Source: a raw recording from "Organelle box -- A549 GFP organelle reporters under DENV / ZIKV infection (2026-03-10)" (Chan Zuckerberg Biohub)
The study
Live A549 human lung adenocarcinoma cells, each well carrying one GFP-tagged organelle marker, were imaged in 3D every 6 h on a spinning-disk confocal, in two uninfected wells, a Dengue-virus well and a Zika-virus well.

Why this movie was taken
It is one of 16 Zika fields (well D2) filmed with this marker, in a collection made to record organelles and cell shape under infection; 31 uninfected and 16 Dengue fields accompany it. It was not chosen for its content and may be uneventful. Left panel: GFP-tagged H2BC21, a chromatin marker, as a maximum projection that may not span the whole cell depth; gamma 0.7, and the brightest parts can saturate. Right panel: label-free phase of the same field, one plane, reconstructed from brightfield. Scale 0.353 µm per pixel. Four frames, at 0, 6, 12 and 18 h after the first; virus was added a few hours before filming, dose not given. No channel shows which cells are infected. Cells can move, divide or detach unseen between frames. Bleaching, drift and focus are uncorrected.

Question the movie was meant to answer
In a well given Zika virus, do the number, position, shape and chromatin signal of nuclei, and the appearance of the cells in phase, change or stay the same over 18 h?

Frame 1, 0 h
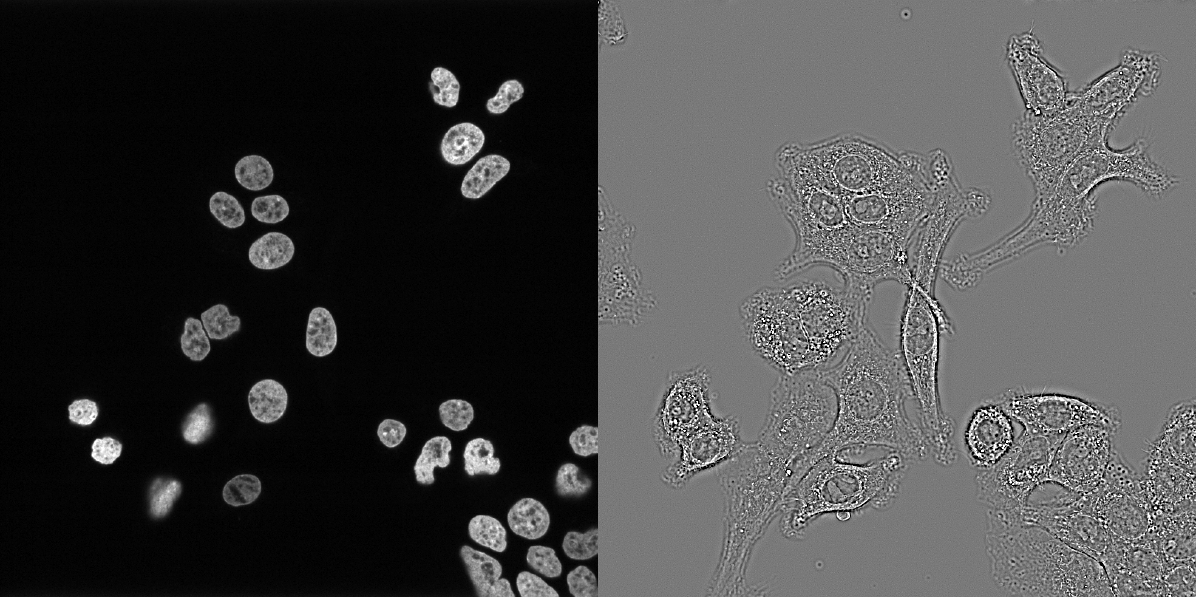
These A549 cells are lung epithelial cells that adhere, spread and grow as islands. H2BC21-GFP is built into their nucleosomes, so it reports how chromatin is packed: dense at the nuclear rim and in clumps, excluded from nucleoli, and compacted into chromosomes at mitosis. Zika is known to replicate on cytoplasmic ER membranes, so chromatin is an indirect readout, through nuclear deformation, division or death.

A few hours after virus addition, the population looks largely viable. About thirty nuclei are in interphase, most with smooth outlines and dark nucleolar holes, and I see no clear mitotic figure. Most cells are flat, with broad lamellae, and one is stretched into a spindle. Two small, bright nuclei of nearly equal size in neighbouring compact cells may be recent daughters.

There is variation already. The lower-right island has two deeply notched nuclei and, at its edge, a rounded cell with a small nucleus containing bright chromatin spots. A granule-filled pair has lobed nuclei. In other Zika-infected A549 cells, replication membranes gather around the nucleus and later to one side of it, in about 80% of cells by 24 h (PMC13288479), and such a mass could press on it. But nuclei in an uninfected well of this experiment are notched at least as often, and this is early, so infection cannot be inferred. Brightness differences may reflect expression level or compaction; the two blurred nuclei are probably out of focus.

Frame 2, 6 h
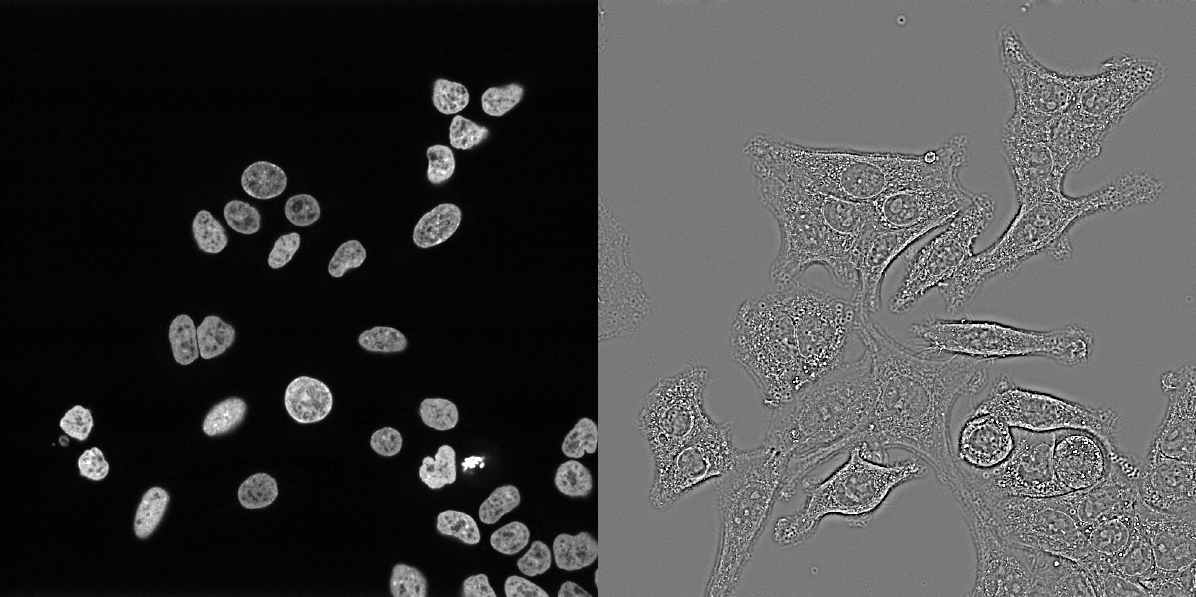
The population is still migrating and dividing, with no collective collapse that would suggest virus-driven killing. About thirty nuclei have become roughly thirty-five, with gains inside the upper island and the upper-right group, where one large nucleus in each has probably given two smaller ones of matching brightness. The spindle cell is gone from its former position, and two elongated cells with smaller nuclei now lie nearby, probably its daughters, though lineage cannot be traced across six hours.

In the lower-right island, one notched nucleus has apparently been replaced by a compact, very bright chromatin cluster inside a rounded cell. Mitosis is likely: the mass is lumpy like chromosomes and the cell is a smooth sphere without blebs. Its small area is weak evidence for apoptosis, because chromosomes may lie outside the projection; an uninfected well shows a similar mass in a round cell with two nuclei in its place 6 h later. The adjacent nucleus is still lobed.

The granule-filled pair's nuclei have become smoother and about a quarter larger, so that deformation was reversible and weak evidence for infection. The small, bright pair has also grown, by roughly a fifth, as expected of recent daughters in G1. A faint rimmed body about 3 µm wide beside one may be a micronucleus. The blurred nuclei now show sharper chromatin, supporting a focus explanation.

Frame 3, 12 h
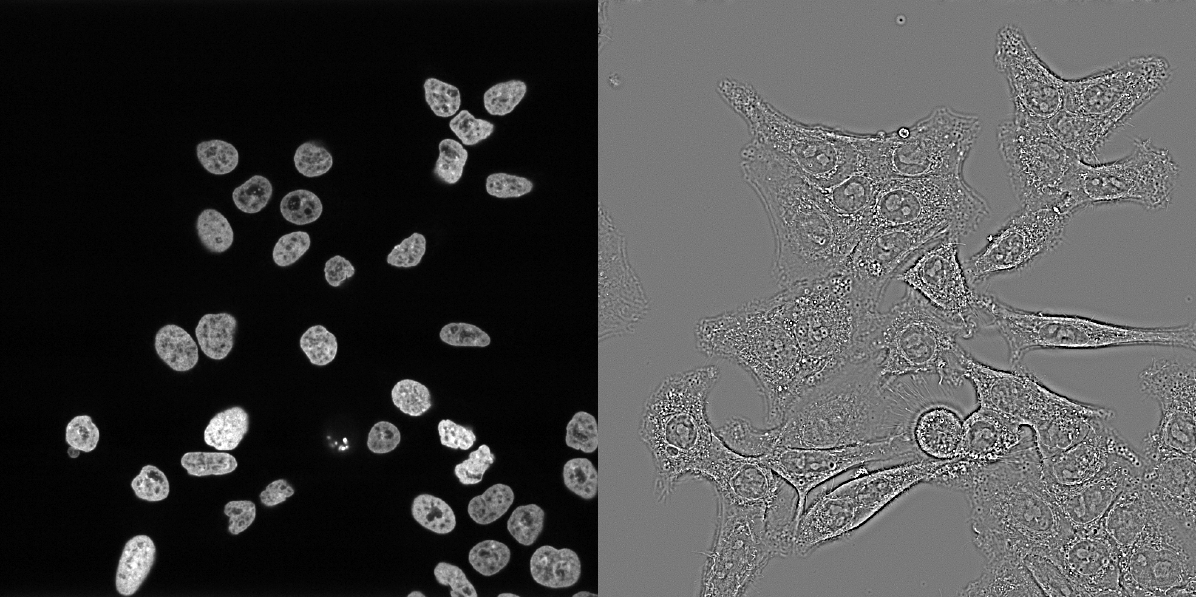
The population is still growing and rearranging, mainly by division: about thirty-five nuclei have become nearly forty, and most cells are spread and in contact, so there is no field-wide killing. The largest nucleus at 6 h, about 240 µm² and bright enough for a replicated genome, is gone; two nuclei near its site, each of about 150 to 160 µm² and roughly half its chromatin signal, are probably its daughters.

The lumpy chromatin mass in the lower-right island has given way to two bright, irregular nuclei of similar size and signal. They are probably its daughters, which favours mitosis, although one could be the formerly lobed neighbour. Two small notched nuclei now share one cell outline near the site of a formerly single nucleus, probably another recent division. Reassembling nuclei can be irregular without virus-induced deformation.

One rounded cell at the island's edge now holds only scattered bright chromatin pieces. It is probably in mitosis, with most chromosomes outside the projected depth: it is a smooth sphere without blebs, and fine strands like retraction fibres fan out from it. A round cell in an uninfected well likewise showed only specks of chromatin, and two nuclei lay in its place 6 h later. Apoptosis is not excluded, and the cell's earlier identity is uncertain; the formerly lobed nucleus is one candidate.

The granule-filled pair's nuclei have grown to about 200 µm² each and one is shallowly indented, consistent with growth towards division or flattening. The small bright nuclei persist and keep growing, one with a small adjacent body, probably a micronucleus.

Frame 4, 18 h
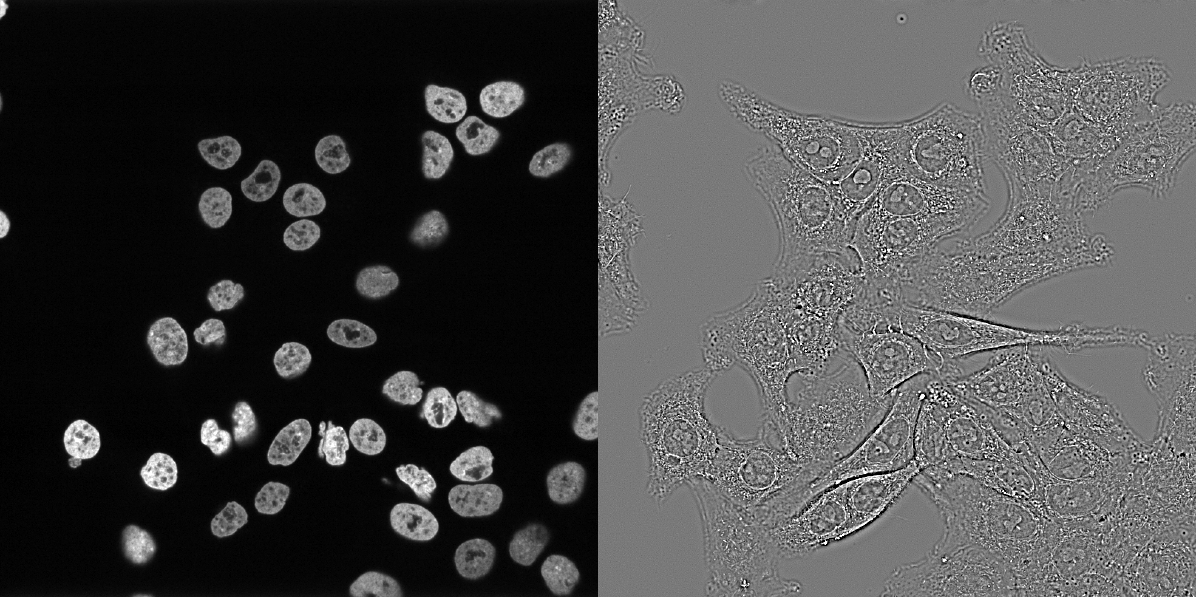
The population is still dividing and spreading: nearly forty nuclei have become a little over forty, with a few entering at the edges, and no wave of death is visible. In the granule-filled pair, one nucleus of about 200 µm² has probably divided, as two small notched nuclei of about 90 and 110 µm² now sit beside the large one. The large bright nucleus below has likewise given way to two compact bright ones of about 110 µm² each. The notched pair from 12 h is smoother and somewhat larger overall, supporting post-mitotic nuclear reassembly.

The rounded cell with scattered chromatin is gone, and spread cells fill its place. A ragged, flap-edged nucleus lies there, and a second jagged one of similar size and brightness lies about 30 µm away, with a faint chromatin scrap beside it. They are probably the two daughters, so the cell would have completed mitosis with some chromosome segregation error, but either could be a migrated neighbour, and detachment of a corpse is not excluded. Ragged and lobed nuclei also occur in the uninfected wells, so they do not point to the virus.

The body beside one small bright nucleus persists, favouring a micronucleus. That nucleus and its sister are now about 1.7 times their first area, and their chromatin signal has risen as it might in S phase, though focus could contribute. Nuclear irregularity remains local, with no clear Zika effect by 18 h.

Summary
A549 cells live in adherent islands, where they crawl, spread and divide. H2BC21-GFP sits in their nucleosomes and follows chromatin through that cycle. At 0 h, about thirty interphase nuclei mostly have smooth outlines and nucleolar holes, with a few notched ones. By 6 h there are about thirty-five, the spindle-shaped cell has probably divided, and one smooth rounded cell holds a compact, lumpy chromatin mass. By 12 h two matched bright, irregular nuclei lie near that site, making mitosis the likely reading, and the largest nucleus has given way to two of about half its chromatin signal. Another smooth rounded cell with strands like retraction fibres then shows only scattered chromatin, probably a mitosis mostly outside the projection. By 18 h spread cells and two ragged nuclei lie there, plausibly its daughters; apoptosis with detachment is less likely but not excluded. Nuclei now number a little over forty, partly through entry at the edges. The granule-filled pair loses its early lobes by 6 h, grows to about 200 µm² per nucleus by 12 h, and one member has probably divided by 18 h. Cell contacts increase throughout, without population-wide rounding or chromatin collapse.

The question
The movie answers partly. Nuclear number rises at every step (about 31 to 43), positions shift as cells migrate and divide, and most cells stay spread with ordinary textured chromatin. Shape and chromatin changes are local and mostly fit the cell cycle: condensed masses in round cells, then small notched nuclei that grow and smooth. Irregular nuclei do not become commoner (6 of 26 whole nuclei at 0 h, 5 of 39 at 18 h). Three uninfected fields of the same experiment also gain nuclei (about 1.5-fold, against 1.4-fold here, edges uncorrected) and contain irregular nuclei and the same kinds of rounded cells. Nuclear brightness cannot be compared rigorously because focus, saturation and bleaching vary. The movie argues against widespread killing in this field by 18 h, but infection is unmarked and the sample is one field, so it cannot show a Zika effect or its absence.

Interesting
1. Two upper-island nuclei enlarge their biggest nucleolar hole from about 8 to 9 µm² at 0 h to 16 to 18 at 12 h and 14 to 22 at 18 h, while nuclei that are probably newly divided have small ones. Nucleolar fusion and growth through G1 is the simplest cause. Uninfected fields contain holes just as large (up to 23 µm²), and Zika instead disrupts nucleoli in neural cells (PMC5709411), so a viral cause has low confidence. Test with nucleolin and capsid staining, and nucleolar area in tracked cells of matched uninfected fields.

2. A chromatin body about 3 µm wide stays beside one compact bright nucleus from 6 to 18 h, and two ragged nuclei, one with a chromatin scrap, appear around a former round cell at 18 h. Segregation errors are plausible. Zika raises micronuclei and lagging chromosomes in neural progenitors (PMC5180086), but ragged nuclei occur in the uninfected wells here too: a micronucleus is likely, a viral cause unproven. Test with 5-minute imaging, lamin and centromere labels, and a viral antigen stain.

3. A small-nucleus cell looks rounded at 0 and 6 h, yet keeps a nuclear outline and nucleoli; at 12 h a similar nucleus with unchanged total signal remains nearby, in a compact cell beside the newly rounded one. It is probably one poorly spread interphase cell, so rounding alone need not mean mitosis or death. Identity is uncertain. Test by frequent tracking with phospho-histone H3 and cleaved caspase-3 staining.

